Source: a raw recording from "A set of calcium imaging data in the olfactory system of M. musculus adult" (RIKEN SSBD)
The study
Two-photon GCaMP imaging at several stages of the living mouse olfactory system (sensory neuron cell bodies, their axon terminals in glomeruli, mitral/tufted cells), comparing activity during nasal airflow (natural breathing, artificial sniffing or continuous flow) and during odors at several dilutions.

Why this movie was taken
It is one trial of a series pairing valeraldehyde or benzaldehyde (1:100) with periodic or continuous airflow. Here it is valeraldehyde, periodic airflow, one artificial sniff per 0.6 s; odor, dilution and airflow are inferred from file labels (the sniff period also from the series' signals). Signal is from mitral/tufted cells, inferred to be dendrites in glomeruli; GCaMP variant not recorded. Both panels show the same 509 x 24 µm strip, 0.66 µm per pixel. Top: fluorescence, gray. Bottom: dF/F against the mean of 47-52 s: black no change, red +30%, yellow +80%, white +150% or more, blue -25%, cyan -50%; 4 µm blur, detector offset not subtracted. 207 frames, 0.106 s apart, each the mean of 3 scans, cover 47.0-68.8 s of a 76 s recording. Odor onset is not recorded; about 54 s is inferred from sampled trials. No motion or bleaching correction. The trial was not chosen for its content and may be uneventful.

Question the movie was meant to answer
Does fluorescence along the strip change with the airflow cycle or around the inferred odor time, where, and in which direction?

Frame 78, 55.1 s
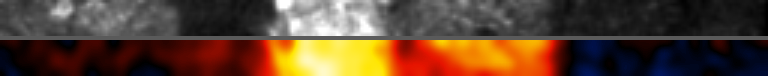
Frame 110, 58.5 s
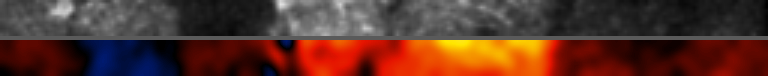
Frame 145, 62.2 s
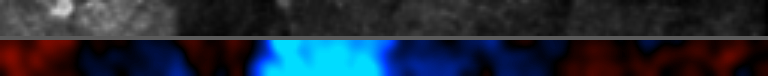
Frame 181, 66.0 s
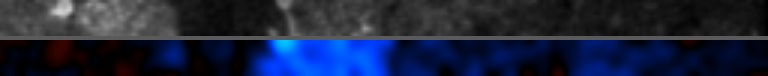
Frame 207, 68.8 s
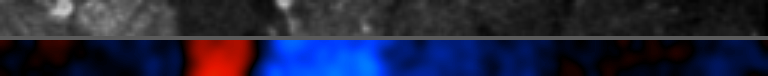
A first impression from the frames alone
The most airflow-driven glomerulus falls silent after odor, then recovers its sniff peaks before its floor. Seen: dF/F falls from about +60% at 60.1 s to below -40% by 61.1 s and holds near -45% for over 3 s with only small ripples. Sniff-timed rises return from about 65.0 s and are nearly full by 68.6 s, while troughs rise only from about -45% to -37%. The touching odor-responsive region beyond it only decays to about baseline after the same offset. Inference: a tonic component is lost and recovers more slowly than phasic input. This could reflect adapted sensory neurons, presynaptic GABA-B inhibition or intrinsic hyperpolarization. Airflow sensitivity and after-suppression may share one receptor-level cause. The constant trough may partly be GCaMP's lower limit plus the unsubtracted detector offset.

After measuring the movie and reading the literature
After one odor, one glomerulus ignores air puffs
After about six seconds of valeraldehyde, one glomerulus in a mouse's olfactory bulb nearly stopped responding to air puffs for four to five seconds (2 of 2 trials with puffs), then regained its puff response ahead of its resting signal; benzaldehyde did much the same to another glomerulus about 130 micrometres away (1 of 1).

What could not be tested comes first: there are no odor-free trials, terminal recordings or drug tests here, and all six trials come from one strip. Cause and generality are therefore open.

What is seen is clear. A mitral/tufted glomerulus, G, follows every artificial sniff before odor and responds strongly to about 6 s of valeraldehyde. When odor ends its signal falls to an average dF/F of -46%, and its sniff-locked signal drops to about a tenth, staying below a fifth for nearly 5 s. This happens in 2 of 2 periodic trials; the level also falls in the continuous-flow trial, 3 of 3 in all. It does not last after benzaldehyde (0 of 3), where G dips for about a second and resumes sniffing. Another glomerulus, L, about 130 µm away, shows the reverse: its level falls in 3 of 3 benzaldehyde trials and its sniff response vanishes in the one periodic trial, but neither happens after valeraldehyde. The neighbours sniff on in the same frames, fully or nearly so in trial 70 and at about 70% in region R of trial 71, and tissue structure is stable. Lateral motion, airflow failure and averaging of scans therefore cannot be the cause.

The aftereffect thus belongs to an odor-glomerulus pair. That weakens the first reader's link to airflow sensitivity: L is weakly airflow-driven, and G keeps most of its airflow response after an odor that excites it. Neither response size nor decline during odor predicts it.

The recovery order holds in 3 of 3 silenced cases. In the main movie sniff amplitude is 45%, 60% and 76% back when the floor-corrected mean is 25%, 43% and 59%. The margin depends on the floor and almost vanishes without one, and early windows reverse for low floors. A pulse-only calcium model, with or without indicator nonlinearity, gives a lead of at most about 0.10, so a separate between-sniff component is likely but not proven. 'Nearly full' applies only to swing.

Measurements against one simple story: after benzaldehyde, the non-silenced G recovers its level before its amplitude, and R loses two thirds of its sniff amplitude with an almost normal level. L's sniff phase returns shifted in one trial, while G's does not in two.

Reduced sensory drive is the best guess: suppressed mitral/tufted calcium usually accompanies reduced glutamate, and prolonged odor reduces peripheral input (the nearest opened paper). Feedback and intrinsic inhibition remain open. The likely source paper and key afterimage papers could not be opened. I rate this a repeatable new case of odor-specific after-depression, notable because it removes a response to plain air.

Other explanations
1. Presynaptic GABA-B or other feedback on OSN terminals: fits local, odor-specific silencing; near-zero sniff response for seconds seems long (inference). Untested. 0.15.
2. Intrinsic mitral/tufted afterhyperpolarization or intraglomerular inhibition: fits; untested without terminal imaging. 0.2.
3. Lateral inhibition from other glomeruli: strip edges do stay 6-14% above pre-odor after valeraldehyde (columns 0-79 and 680-759, trials 70 and 71), and glomeruli outside the strip are unseen, so it is not excluded. Against: G falls to a third while its immediate neighbour R stays near its pre-odor level. 0.1.
4. Residual odor acting as antagonist, or slow clearance: fits; untested. 0.1.
5. Airflow failure, lateral motion or excerpting: rejected, since L and R sniff on in the same frames with unchanged structure. Below 0.02. The weaker sniffs of R in trial 71 could include a small global change, but not one of 90%.
6. GCaMP nonlinearity, accumulation or floor choice creating the recovery ORDER: a pulse-only model with linear or Hill response gives leads of at most about 0.10, while the data give 0.12-0.22 over 22 s (trials 70, 71) and more in L. Floor choice still sets the margin. 0.2 as main cause of the order; it cannot produce the silencing.
7. 'Silenced because most airflow-driven' (first reader): not supported. G keeps most of its airflow response after benzaldehyde, and the silenced L is weakly airflow-driven (amplitude/mean about 0.1 against 0.37). Only two silenced glomeruli, so no correlation can be tested.

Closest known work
PMC4585128 (opened, passages; nearest): 30 s of odor lowers later glomerular odor responses for minutes, stronger for the same odor, attributed to reduced peripheral input. Same: odor-dependent habituation after odor. Differs: tests odor responses, not response to plain airflow. Left as new: seconds-long loss of airflow response by odor-glomerulus pair, and its recovery order.
PMC8059884 (opened, passages): suppressed mitral/tufted calcium nearly always came with reduced glutamate; OSN adaptation offered as one cause. Differs: during and just after odor; no post-odor loss of airflow response or recovery order in the passages read.
PMC7198493 (opened, passages): OMP-knockout receptor neurons fall below basal firing with repeated odor and go silent with mechanical stimulation; heterozygous ones keep firing to repeated odor. Differs: knockout, slices, no glomeruli.
PMC13116878 (opened, passages): glomerulus-specific basal activity depends partly on OSN firing and nasal airflow. Differs: no post-odor silence found.
PMC7378796, PMC3610170, PMC4672005 (opened, passages): sniff-locking, habituation, adaptation during odor; this aftereffect not found in the passages read.
PMC3761593 (Patterson 2013, odor afterimage), PMC6666444 (Lecoq 2009), PMC2566846 (Pirez and Wachowiak 2008): attempted, not open. Leads only; Patterson may already describe post-odor suppression.

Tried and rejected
Lateral drift, duplicated frames, saturation: rejected as causes. Response size, and decline during odor, as predictors: rejected by R2 with benzaldehyde and L with valeraldehyde. Airflow sensitivity as predictor: reversed with benzaldehyde. Pulse-only calcium model, linear and with Hill nonlinearity: leads at most about 0.10, below most of the data. My first statement that no other region stays above baseline after valeraldehyde was wrong: the strip edges do by 6-14%. My first distance (a few tens of µm) was wrong: centres are about 130 µm apart. My earlier 80-100% figure for neighbours holds for trial 70 only; R in 71 is 0.66-0.77. Phase correlation failed for trial 66 because L changes brightness; replaced by landmark shifts. One paper id opened an unrelated paper.

